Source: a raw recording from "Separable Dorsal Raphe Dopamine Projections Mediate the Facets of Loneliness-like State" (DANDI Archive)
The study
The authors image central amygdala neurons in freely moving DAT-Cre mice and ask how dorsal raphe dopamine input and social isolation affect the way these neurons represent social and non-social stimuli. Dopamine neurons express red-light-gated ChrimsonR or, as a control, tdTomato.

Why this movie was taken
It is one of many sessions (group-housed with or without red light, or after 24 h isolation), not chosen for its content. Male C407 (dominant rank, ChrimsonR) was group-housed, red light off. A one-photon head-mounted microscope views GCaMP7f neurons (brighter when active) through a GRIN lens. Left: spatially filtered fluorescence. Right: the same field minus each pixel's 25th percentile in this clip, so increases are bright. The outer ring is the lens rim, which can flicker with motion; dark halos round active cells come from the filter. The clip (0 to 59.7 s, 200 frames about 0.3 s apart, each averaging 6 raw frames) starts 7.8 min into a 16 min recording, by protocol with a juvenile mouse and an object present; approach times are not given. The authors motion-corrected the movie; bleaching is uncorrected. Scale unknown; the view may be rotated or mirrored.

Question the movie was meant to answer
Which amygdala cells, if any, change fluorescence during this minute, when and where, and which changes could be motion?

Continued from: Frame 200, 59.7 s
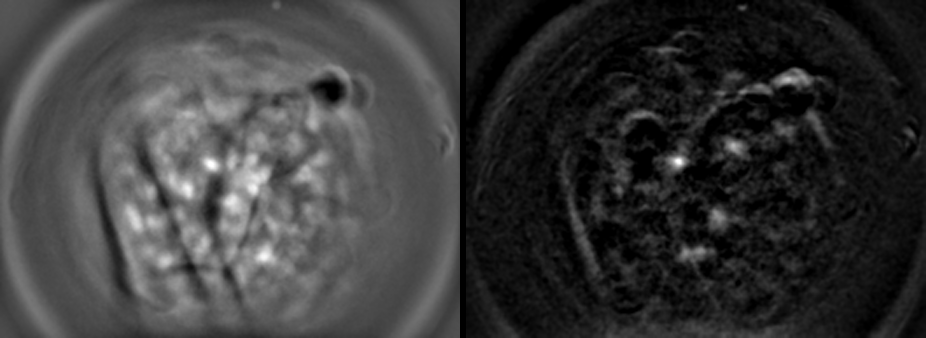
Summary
Central amygdala neurons, mostly GABAergic, report firing through calcium entry that brightens GCaMP7f. During this minute small groups became active in changing combinations, and several neurons were recruited repeatedly, while the tissue shifted beneath the lens. At the start, displacement was strong, though several somata stayed bright and slowly faded as it subsided. One soma climbed to a peak near 12 s and tapered through 19 s. A briefer transient peaked elsewhere near 17.1 s. A lower cell rose from about 18 s and a central soma from about 20 s, followed by their neighbours; several separated cells brightened together near 33 s. Another transient appeared at 37.2 s, then far-side cells near 39.6 s. A soma where the vessels converge rose from about 39.5 s, and one across the central vessel from 44.4 s. Four cells remained raised at 56.1 s and then dimmed modestly, while the first long-active soma probably resumed by 59.7 s. Rises lasting seconds suggest repeated spiking, but no spikes were measured.

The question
Partly. Individual neurons very probably changed calcium: soma-confined rises stayed in place while vessel and rim edges were weak, and the onsets of 34 measured rises were no closer to tissue shifts than chance. The best evidence is the long-active soma (11.7 s), the transient at 16.5 to 19.2 s, the central and lower somata (24.9 s), the opposite-rim soma (25.2, 31.5 and 48.9 s), the cells at 33.9 s, and the vessel-convergence and across-vessel somata (45.9 to 49.5 s, 56.1 s). Vessel bands, dark-spot border, lens rim and field-wide mottling probably show motion, especially at 0, 14.7, 32.7, 54.6 and from 57 s. Some spots that first appeared with shifts, such as the far-side soma at 14 s, outlasted them and fired again later, so they were probably neurons; others remain uncertain. Baseline subtraction can hide persistently active cells, and missing approach times prevent any link to juvenile or object.

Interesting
1. The same neurons join different active groups. The across-vessel soma matches the partner of the brightest soma at 24.9 s within a small fraction of a soma width, the opposite-rim soma and the 17.1 s cell each fired three times, and the far-side soma probably did so too. I am fairly confident, though overlapping cells could mimic this. Extract traces with motion and neuropil controls, and compare their coactivity across the full session.

2. Three separated cells began to rise within about a second near 33 s, perhaps from common input. Confidence is low to moderate: it is one event, it began during a shift, and only its persistence in quiet tissue argues against motion. Test coincidence against time-shuffled traces, aligned to scored behaviour and accelerometer data, then silence candidate inputs.

3. Calcium fell slowly in nearly every cell here. Measured transients took roughly 2 s or more to halve, far longer than the 0.28 s half-decay of GCaMP7f after brief stimulation in fly neurons (PMC10060165). Rises to peak ranged from about 1 to over 5 s without an obvious division into brief and sustained cells. Tapering firing, slow clearance or indicator buffering could explain this, so a slow fall alone does not prove continued firing; the multi-second climbs are better evidence. Compare event shapes across sessions and mice, identify cells with genetic markers, and record spikes alongside GCaMP7f in slices, with dopamine-receptor drugs.

